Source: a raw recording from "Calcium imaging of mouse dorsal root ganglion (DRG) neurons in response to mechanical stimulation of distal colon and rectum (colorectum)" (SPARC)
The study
The authors image whole mouse dorsal root ganglia (DRG), ex vivo and still connected to the colorectum, to characterise how colorectal afferents respond to mechanical and chemical stimuli and where these neurons lie. VGLUT2 sensory neurons express GCaMP6f, which brightens when calcium rises.

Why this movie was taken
It is one of many recordings across ganglia, mice and stimuli. This is the L5 DRG of a female, 29.7 weeks, saline group. The stimulus, read from the file name, is probably graded colorectal distension (15 to 60 mmHg steps); onset times are not recorded. Only a small share of a ganglion's neurons serve the colon. Top: widefield GCaMP6f fluorescence, reduced in size. Bottom: same field, aligned, each spot's rise over baseline relative to its surroundings (black none, white 4%), lightly smoothed in space and time; one contrast throughout. It hides field-wide changes; focus shifts, movement or drifting debris can light it up, and rings or crescents during shifts are probably dust. 175 frames, 0 to about 35 s (timed from this mouse's other recordings), one in 12 of 2100 kept, so brief events can be missed. Scale unknown. Nobody chose it for what it shows; it may be uneventful.

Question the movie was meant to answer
Do any neurons in this ganglion change their calcium signal during the recording, and if so which, when and how?

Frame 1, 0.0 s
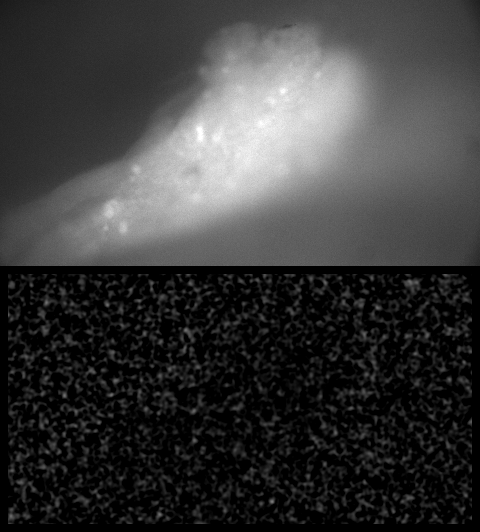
This L5 dorsal root ganglion houses the cell bodies of sensory neurons, each sending one axon branch to the periphery and another to the spinal cord. The swollen body of the tissue is the ganglion, and the tapering strand at one end is probably nerve or root, carrying their axons. In colorectal afferents generally, stretch of the gut wall opens mechanosensitive channels in the endings. The resulting spikes travel to the ganglion and invade the soma, where voltage-gated calcium channels let calcium in and GCaMP6f brightens within a fraction of a second, then dims over about a second as calcium is cleared. Distension, if that is the stimulus, should therefore light up a few scattered somata while most VGLUT2 neurons, serving skin and muscle, stay quiet.

At the start the ganglion appears at rest. A few somata, in the middle of the ganglion and clustered near the tapering end, stand out over a diffuse glow from out-of-focus neurons and neuropil. Their steady brightness could mean high GCaMP6f expression, raised resting calcium in stressed cells, or autofluorescence; one frame cannot separate these. The rise-over-baseline map shows only fine grain, as strong outside the tissue as within it, so no neuron is detectably above its baseline yet.

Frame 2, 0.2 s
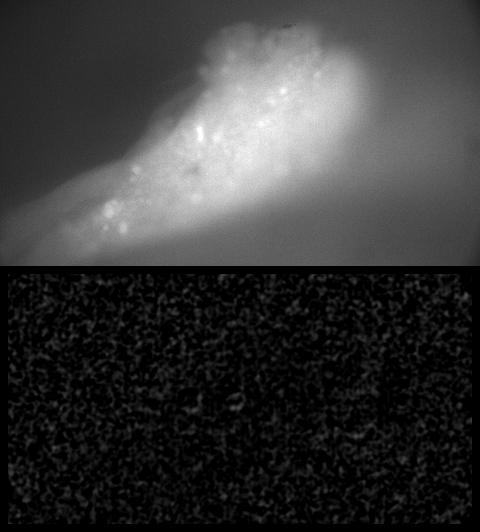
No neuron has clearly fired in this first fifth of a second, and the ganglion still looks at rest. The bright somata in the middle and near the tapering end keep the same places and essentially the same brightness, so their glow is at least steady over this interval, though that still does not separate high GCaMP6f expression from raised calcium or autofluorescence.

In the rise-over-baseline map, two faint crescents appear mid-ganglion, one close to the brightest soma. A calcium rise in a soma should fill the cell body as a compact spot, because calcium entering across the membrane spreads through the cytoplasm and GCaMP6f is present throughout it. Thin arcs beside dark patches fit a slight shift of tissue or focus, or dust, better than spiking. A weak onset cannot be excluded, and would have to grow into a filled spot to count as a response.

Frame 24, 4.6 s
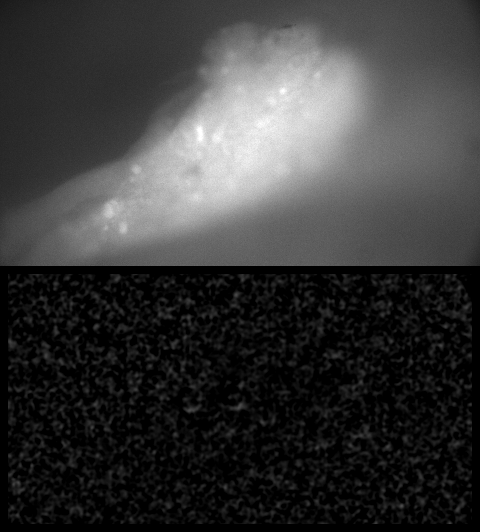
No neuron shows a detectable calcium rise through 4.6 s, so the ganglion still appears to be at rest. The bright somata in the middle and near the tapering end hold their brightness, without the jumps and decays that bursts of spikes would cause. They are probably not firing in bursts, although a steadily high calcium level would look the same.

The two mid-ganglion crescents persist but neither grows nor fills into a cell body. Both are brightest along the same lower edge, as expected if the aligned tissue is slightly displaced relative to fixed dust. Two independent neurons would be unlikely to match in this way, so the weak onset left open earlier now looks improbable.

This quiet could mean that distension has not begun, or that no colorectal afferent in focus has been recruited. Single spikes or deep somata may also raise the signal too little to emerge from the grain.

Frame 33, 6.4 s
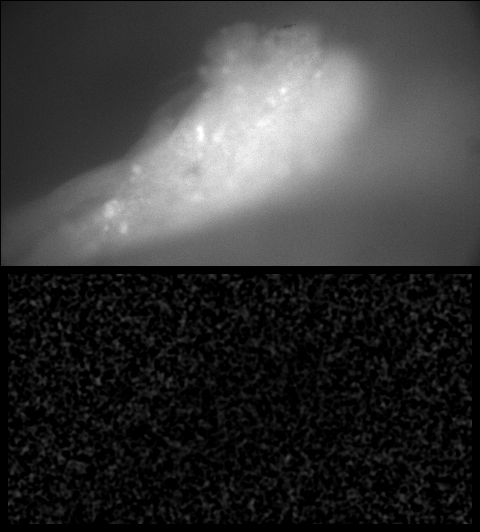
The ganglion is pulled slightly out of place at about 5.2-5.4 s and stays there, while its neurons remain quiet through 6.4 s. No soma brightens as a compact spot, and the bright cells in the middle and near the tapering end keep their brightness. GCaMP6f rises that built up and lasted about a second should have left a trace across these frames, so sustained firing in the in-focus somata is unlikely. Single spikes or very brief bursts could still be missed.

The two mid-ganglion crescents weaken together from 4.8 s and are lost in the grain by about 5.6 s, as tissue sliding against fixed dust would make them do. Two other recordings of this ganglion shift at about 5-6 s as well, so a timed cause is likelier than a chance change in bath flow. In earlier work with this preparation the colorectum was filled in 5-s pressure steps (PMC6513768), and the first step tugging on the attached nerve would produce such a sudden, held displacement. That is an inference: the pressure itself is not recorded.

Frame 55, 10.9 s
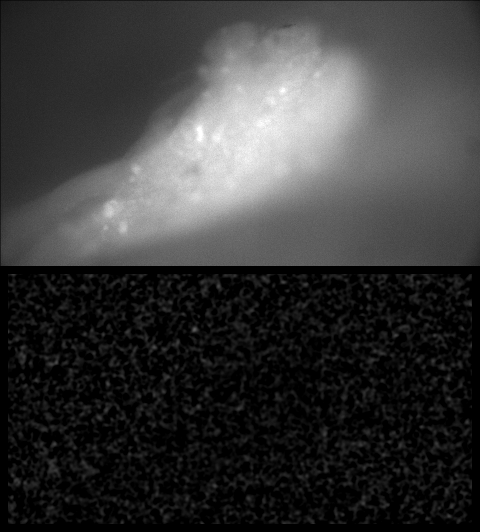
The ganglion slides back to its starting position at about 9.9-10.1 s, nearly 5 s after it was displaced, and its neurons stay quiet through 10.9 s. No soma brightens clearly above the grain and then decays, and the bright cells mid-ganglion and near the tapering end keep their brightness. The mid-ganglion crescents return faintly at 10.1-10.5 s on the same lower edges as at the start, which is what fixed dust should do when the tissue returns to its old place. A hold of nearly 5 s fits one distension step being applied and released, although the pressure is not recorded. If so, the first step recruited no detectable neuron here.

At 10.9 s, one faint point appears beside the lobed margin, and weak patches lie along the tapering strand. The point seems to sit at or just outside the tissue edge, where a neuronal soma is unlikely. The patches are scarcely above the grain and come while the tissue is still shifting, so slight movement of the strand's edge could explain them. Either would have to persist and fill a cell body to count as a calcium response.

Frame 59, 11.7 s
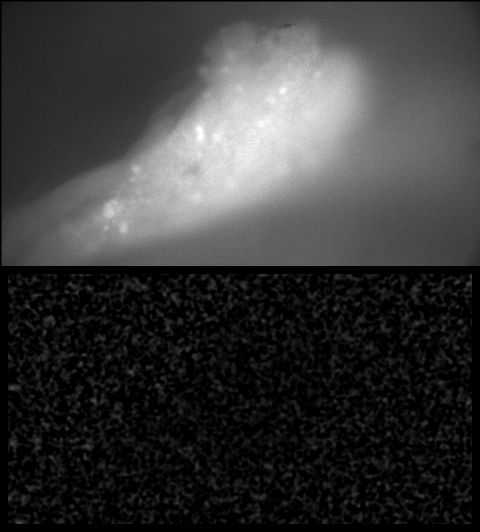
The ganglion is displaced a second time at about 11.1-11.5 s, and its neurons still do not respond detectably through 11.7 s. The shift goes the same way as the first and a little farther, as a second, stronger distension step pulling on the attached nerve would make it; the pressure is not recorded, so this remains an inference.

Neither candidate from the last note becomes a calcium response. The point at the lobed margin is still faintly present at 11.1 s, then lost in the grain by 11.3 s, without spreading to fill a cell body. A burst large enough to load a soma with calcium would usually leave a GCaMP6f tail of about a second, because pumps and buffers clear calcium slowly. So brief and small a signal at the tissue edge is more likely noise, stretched by the temporal smoothing, or a passing particle. The patches along the tapering strand also fade without travelling or sharpening, and they came and went with the shift, which fits movement better than activity in its axons. The bright somata mid-ganglion and near the tapering end show no rise.

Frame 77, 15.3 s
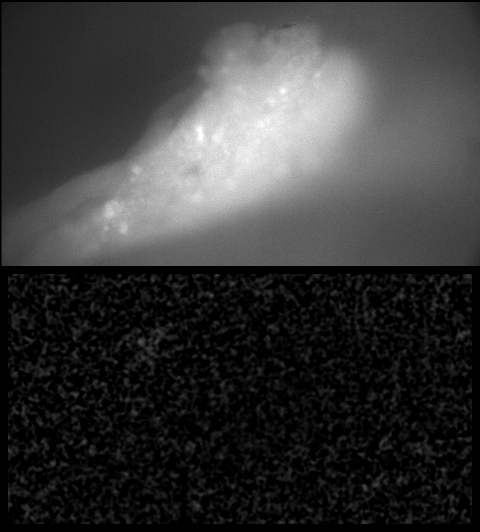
The ganglion is held in its second displaced position, and its neurons show no convincing calcium response through 15.3 s. The bright somata mid-ganglion and near the tapering end show no rise. In the lobed part, a small spot stands out briefly at 13.5-13.9 s, at about 0.8% over baseline, then vanishes. It is stronger than anything else in that tissue so far, so one or two spikes in a soma are possible, but the fluorescence itself shows no clear step. A small point near the rounded end also begins to lift out of the grain.

A larger, softer object crosses the field. It darkens the tissue near the tapering end at 14.3-14.7 s, moves toward the ganglion's shoulder by 14.9 s, and by 15.3 s brightens the bath beside the flank. Calcium stays within its cell, so this is most likely out-of-focus debris, which dims the glowing tissue behind it and scatters light over the dim bath. The darkening near the tapering end is its shadow and not calcium clearance.

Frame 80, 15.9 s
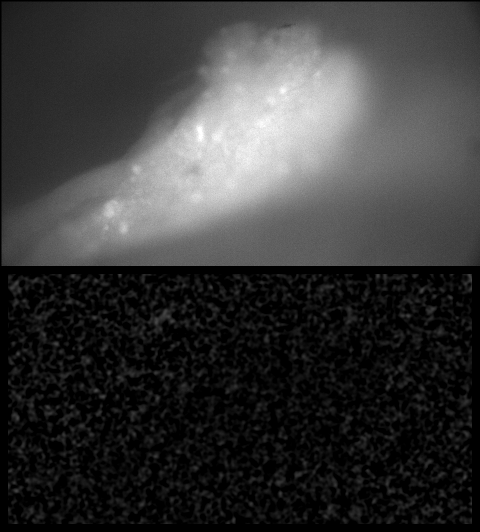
The ganglion's neurons remain at rest through 15.9 s: the somata mid-ganglion and near the tapering end hold their brightness, and none stands out from the grain as a filled spot. The tissue is still held in its second displaced position, so if this is a distension step it has lasted more than 4 s without recruiting a clear responder.

The patch in the bath beside the ganglion's flank is clearest at 15.5 s, when it stretches into a loose streak, then weakens at 15.7 s and lies farther toward the lobed end by 15.9 s, still outside the tissue. A calcium rise in a soma would stay within that cell and fade in place. Because the same object could be followed from the tapering end past the ganglion's shoulder, it is very probably debris carried through the bath, perhaps in more than one piece, since its path is not smooth. The bath is dim, so a little stray light makes a large fractional rise there.

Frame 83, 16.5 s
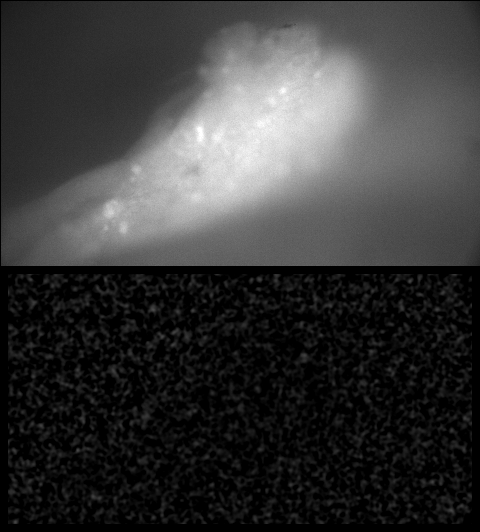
The ganglion slips back from its second displacement at about 16.3 s, some 5 s after it began, and its neurons show no clear calcium transient through 16.5 s. A second hold of this length, again about 5 s, makes a sequence of distension steps a likely cause, though the pressure is not recorded.

One weak candidate remains. A small point inside the ganglion near its rounded end, rising gradually over the last few seconds, now stands slightly above the grain, at only about half a percent. It is compact and lies in tissue where a soma could be, but its climb is far slower than a GCaMP6f response to a burst. Slow calcium accumulation from low-rate firing is possible, and so is a soma drifting gently into focus.

The bath patch moves on toward the lobed end at 16.1 s and is gone by 16.5 s, as passing debris should. The bright somata mid-ganglion and near the tapering end show no rise.

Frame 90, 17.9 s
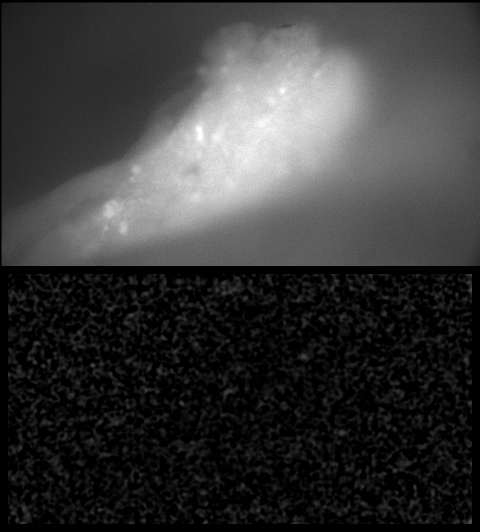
The ganglion is displaced a third time at 17.9 s, farther than before, and none of its neurons shows a fast calcium transient up to then. A weak arc mid-ganglion and a diffuse patch at the lobed margin appear with the shift, as they should if tissue edges and fixed dust move relative to each other. The growing displacements, each held about 5 s, fit rising distension steps, but the pressure is not recorded.

The small point near the rounded end behaves differently. It flickers against the grain, yet averaging over 16.3-17.7 s, while the tissue is back near its earlier position, leaves a compact spot there, and it is still present at 17.9 s. Displacement therefore does not explain it. A soma with slightly raised calcium, perhaps from sparse firing, is possible; so is a slow change of focus, because the rise is only about half a percent and has no sharp onset or decay. The bright somata mid-ganglion and near the tapering end show no filled rise.

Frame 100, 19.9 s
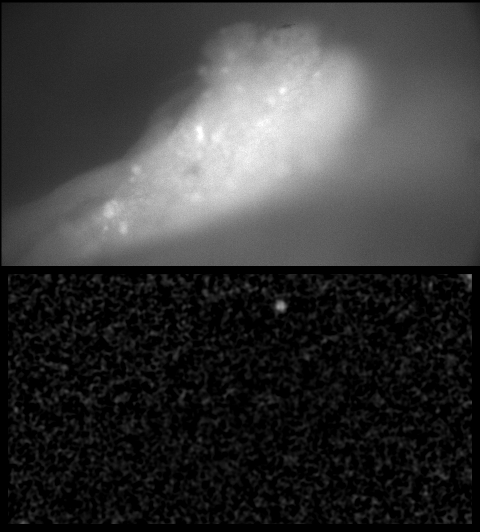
One neuron in the lobed part of the ganglion has very probably begun to fire, the strongest response so far. A faint trace at 18.7-18.9 s returns at 19.5 s and becomes a compact, filled spot by 19.9 s, far above anything else in that tissue and about 2% over baseline; the unprocessed fluorescence rises there too. That is what calcium entering through voltage-gated channels and filling a soma should look like, and a rise within about 0.4 s suits GCaMP6f reporting a spike or short burst. The modest size could reflect few spikes, or out-of-focus light diluting the signal.

Movement is unlikely, because the ganglion holds its third displaced position steadily from 17.9 s while the spot appears. A dark speck lies on the nearby lobed margin, but the spot sits clear of it. Firing starts about 1.6 s into the probable third distension step, which allows a delayed, higher-threshold response or a coincidence. The point near the rounded end stays faintly raised through this time, with no fast transient. A decay in place over a second or two would support firing.

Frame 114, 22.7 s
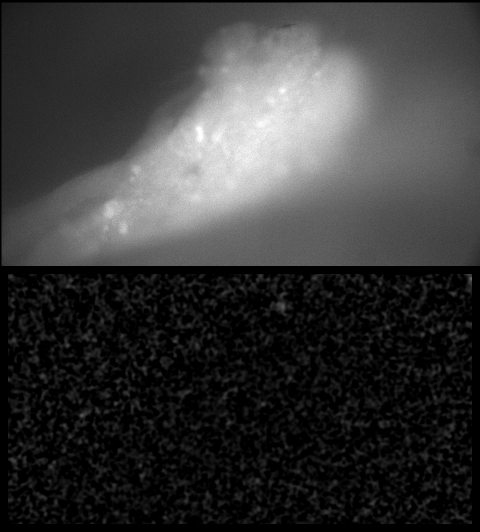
The neuron in the lobed part of the ganglion has very probably fired a short burst and is now recovering. Its compact spot falls slowly in place, reaching half its peak by about 21.4 s and a low point at 21.7 s. In earlier work with this preparation, GCaMP6f resolved single action potentials at up to 4 Hz (PMC6513768), so each transient there was over in a fraction of a second. A half-fall of 1.5 s therefore suggests that more than one spike kept adding calcium while buffers and pumps removed it. The spot neither drifts nor smears, which argues against a passing particle.

A weaker second rise follows in the same place from about 21.9 s, reaching nearly half the first peak at 22.7 s. It is small but stronger than anything elsewhere in the lobed tissue, so the cell is probably firing again. Mid-ganglion arcs stay faint and do not fill, as expected while the tissue is held displaced, and no other soma shows a fast response. The firing falls within the probable third distension step, but one cell's activity could also be spontaneous or serve a non-colonic target.

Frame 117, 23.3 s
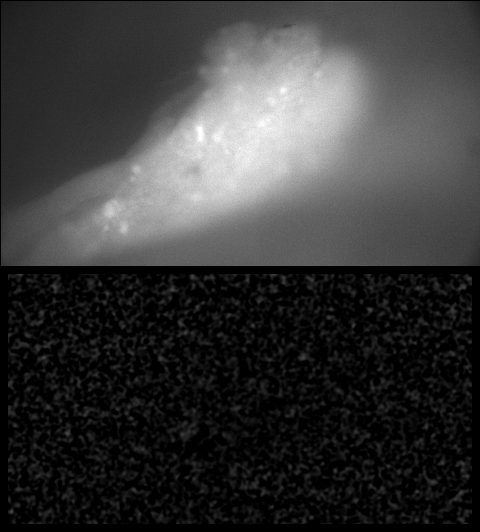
The lobed-part neuron's weaker second rise ends as the ganglion moves back toward its earlier position. The spot is still clear at 22.9 s, at about half the strength of the transient near 20 s, and is lost in the grain by 23.1-23.3 s. A few extra spikes could load the soma with that much calcium. The tissue returns at about 22.9 s, some 5 s after the third displacement began, so the cell's firing falls within the probable third distension step, though one coincidence cannot show that pressure drove it.

The faint point toward the rounded end is visible at 23.1 and 23.3 s, in the same place as before. Because it survives this change of tissue position, sparse firing or slow focus drift fits it better than displacement. By 23.3 s a diffuse patch appears beside the dark speck mid-ganglion, just as the tissue settles, so shading by that speck is its likeliest cause. The bright somata mid-ganglion and near the tapering end show no rise, so no group of afferents is being recruited together, as effective distension might do.

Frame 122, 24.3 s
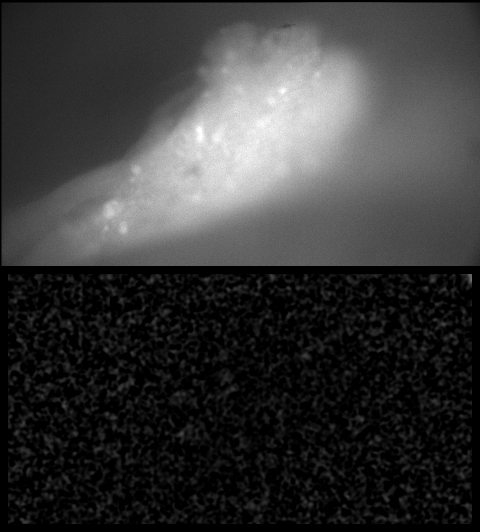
No neuron starts to fire detectably through 24.3 s, and the cell in the lobed part of the ganglion is back at baseline. If that cell is a colorectal afferent, it is not in sustained discharge, since repeated spiking would keep reloading the soma with calcium faster than pumps could clear it.

The diffuse patch at the dark speck mid-ganglion is clearest at 23.5 s, then weakens as a darker area deepens beside it at 23.7 s. A bright and dark pair straddling the speck is what a small displacement or focus change produces, whereas calcium entry would fill one soma without a dark partner.

At 24.3 s the ganglion begins its fourth and largest displacement, about 1.4 s after the third ended, and weak mid-ganglion patches appear with it. The regular spacing fits a programmed series of distension steps. The faint point toward the rounded end was already present before this shift, so it is not caused by it. The bright somata show no rise, and no recruitment of a group of afferents is visible.

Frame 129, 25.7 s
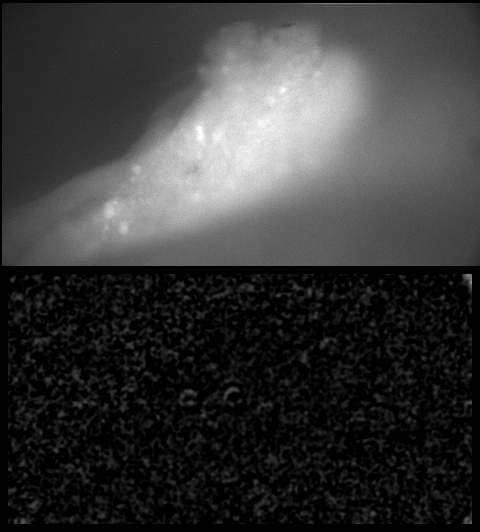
The ganglion is held at its largest displacement, and none of its neurons fires a clear transient through 25.7 s. The paired mid-ganglion arcs return by 24.5 s, and fainter arcs appear at several other places, all brightest along their upper edges and so opposite to the early pair. Neurons at separate sites would not all brighten on the same edge at once, nor reverse together, but dust fixed on the optics would do so as the tissue slides beneath it. A streak at the lobed margin appears with the arcs and is probably the tissue's edge moving.

The displacement is about three times the first one. In this preparation distension was earlier given as four 5-s steps of rising pressure (PMC6513768), and a fourth and largest pull fits the last of these, though bath or stage effects cannot be measured here. A high-threshold afferent should be most active now. The cell that fired near 20 s is instead silent, and the bright somata show no filled rise. The faint point toward the rounded end remains as it was before the shift.

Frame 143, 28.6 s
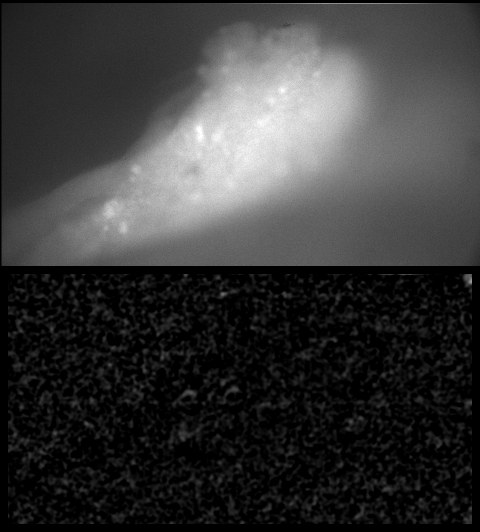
The ganglion stays at its largest displacement, and no neuron fires convincingly through 28.6 s. The mid-ganglion arcs keep their bright upper edges, and a curved streak along the lobed margin comes and goes with them. A diffuse patch beside the mid-ganglion dark speck shows at 27.2 and 28.6 s with a darker area next to it, the pairing already attributed to movement or focus change.

The one signal worth noting in tissue is a small spot in the lobed part, clearest at 27.0 s, weaker at 27.2 s and lost by 27.4 s. It lies at the site of the neuron that probably fired near 20 s, at about half that transient's strength, so one or two spikes are possible. Its fast, brief course suits so few spikes. However, the tissue edges are shifted and the spot is flattened, so movement is not excluded.

A point at 27.6 s, fading by 28.2 s, lies in the bath and is not neuronal. The bright somata show no rise, so no group of afferents is recruited even during what is probably the strongest distension step.

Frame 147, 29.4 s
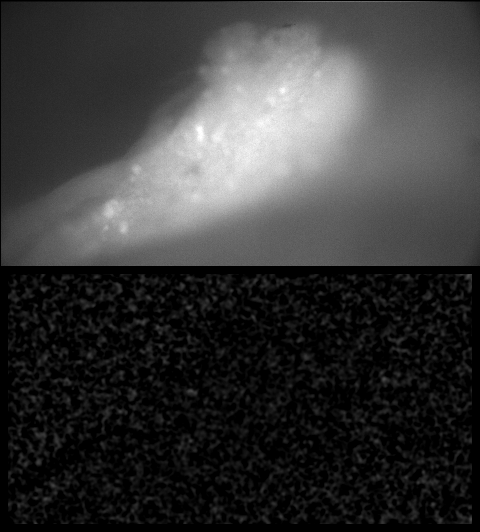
The ganglion springs back from its fourth displacement at about 29.2-29.4 s, some 5 s after it began, and no neuron fires detectably through 29.4 s. The mid-ganglion arcs and the streak along the lobed margin persist to 29.0 s, weaken at 29.2 s and are almost gone by 29.4 s. Separate afferents would clear calcium at their own rates, so this shared loss within about 0.4 s, together with the shift, fits a mechanical cause better than recovery from firing. GCaMP6f is usually kept out of the nucleus, so a hollow ring, like the nearly closed one at 29.0 s, does not by itself rule out a neuron; the shared timing and matching edges do that better.

Four holds of about 5 s, each pulling the ganglion farther than the last, match graded distension transmitted through the attached nerve, although the pressure was not recorded. Only a faint point remains at one ring's site. The lobed-part neuron is quiet as the pull is released, and the bright somata show no filled rise, so no recruitment of afferents is visible.

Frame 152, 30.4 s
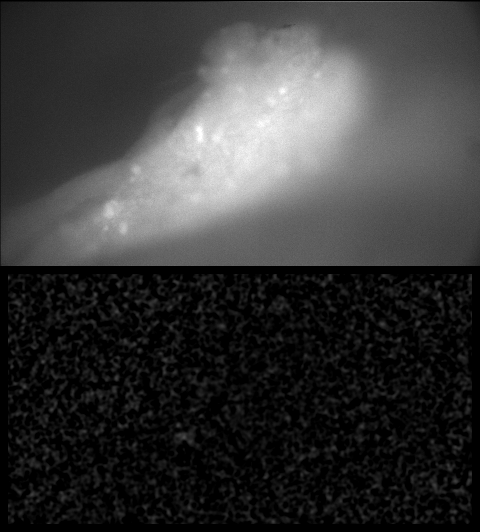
The ganglion's neurons are back at rest, and none fires convincingly through 30.4 s. The last trace at the mid-ganglion ring site is lost in the grain by 29.6 s and the arcs do not return, which fits the tissue having settled after its displacement. If the probable distension steps are over, their release sets off no visible rebound firing in the first second. The neuron in the lobed part shows no clear second burst, and the bright somata mid-ganglion and near the tapering end show no filled rise.

One weak patch emerges at the mid-ganglion dark speck, barely hinted at 30.0 s and a little clearer at 30.2 and 30.4 s. It is diffuse and irregular, and similar patches came and went with earlier shifts. In two other recordings of this ganglion the same place also brightens when the tissue is released. A neuron would be unlikely to repeat that so faithfully, so a change in how the speck shades the tissue beneath, or in focus, is the likeliest cause.

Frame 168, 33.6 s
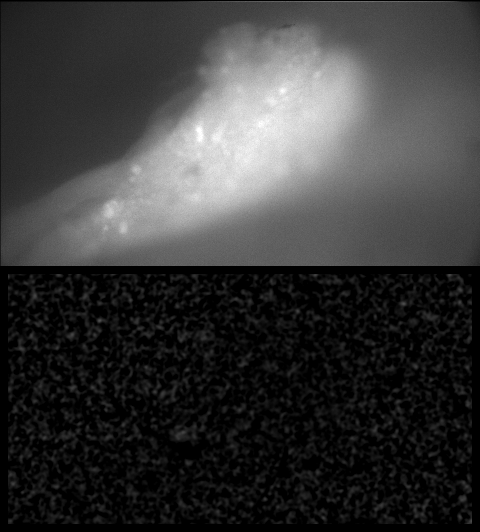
The ganglion's neurons show no large calcium response through 33.6 s. The patch at the mid-ganglion dark speck is still irregular at 31.0 s, weakens by 31.4 s and is lost in the grain by 32.0 s, without becoming compact. It then returns faintly by 33.6 s as a diffuse smudge with a darker area beside it. That pairing has accompanied earlier shifts, so slight focus change or movement at the speck is likelier than repeated weak firing in a soma there, although the arcs stay absent.

A small spot appears in the lobed part at 32.8-33.0 s and is gone by 33.4 s. It lies at the site of the neuron that probably fired near 20 s and is stronger than any fluctuation elsewhere in the lobed tissue, so one or two spikes are likely, at about 1% over baseline. The tissue is not displaced at this time, so movement does not explain it easily. The bright somata show no filled rise, and no group of afferents has been visibly recruited.

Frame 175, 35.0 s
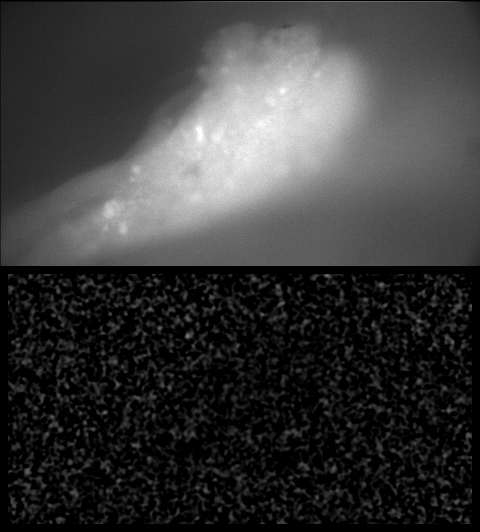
The neuron in the lobed part of the ganglion very probably fires a second strong burst, at the same place as the one near 20 s. A trace at 33.8 s becomes a compact, filled spot that peaks at 34.2-34.4 s, about 2.5% over baseline and slightly stronger than the first, then dims in place to half by 34.8 s and is near the grain by 35.0 s. The fall is about as quick as the rise and much quicker than after the first burst, so calcium probably entered in one brief volley and was cleared without further spikes.

The tissue is not displaced while this happens, no arcs accompany the spot, and the mid-ganglion patch is weakest as it peaks, so movement is unlikely. This burst comes about 5 s after the last and largest displacement ended. If the displacements mark distension steps, the cell fired strongly in the third, not clearly in the fourth, and again with no step. That pattern fits spontaneous firing or a non-colonic target better than a pressure-driven afferent, though a delayed after-discharge is possible. A faint point at the lobed margin at 35.0 s cannot be followed further. The bright somata show no rise, so this ganglion shows clear activity in one neuron and no recruited group.

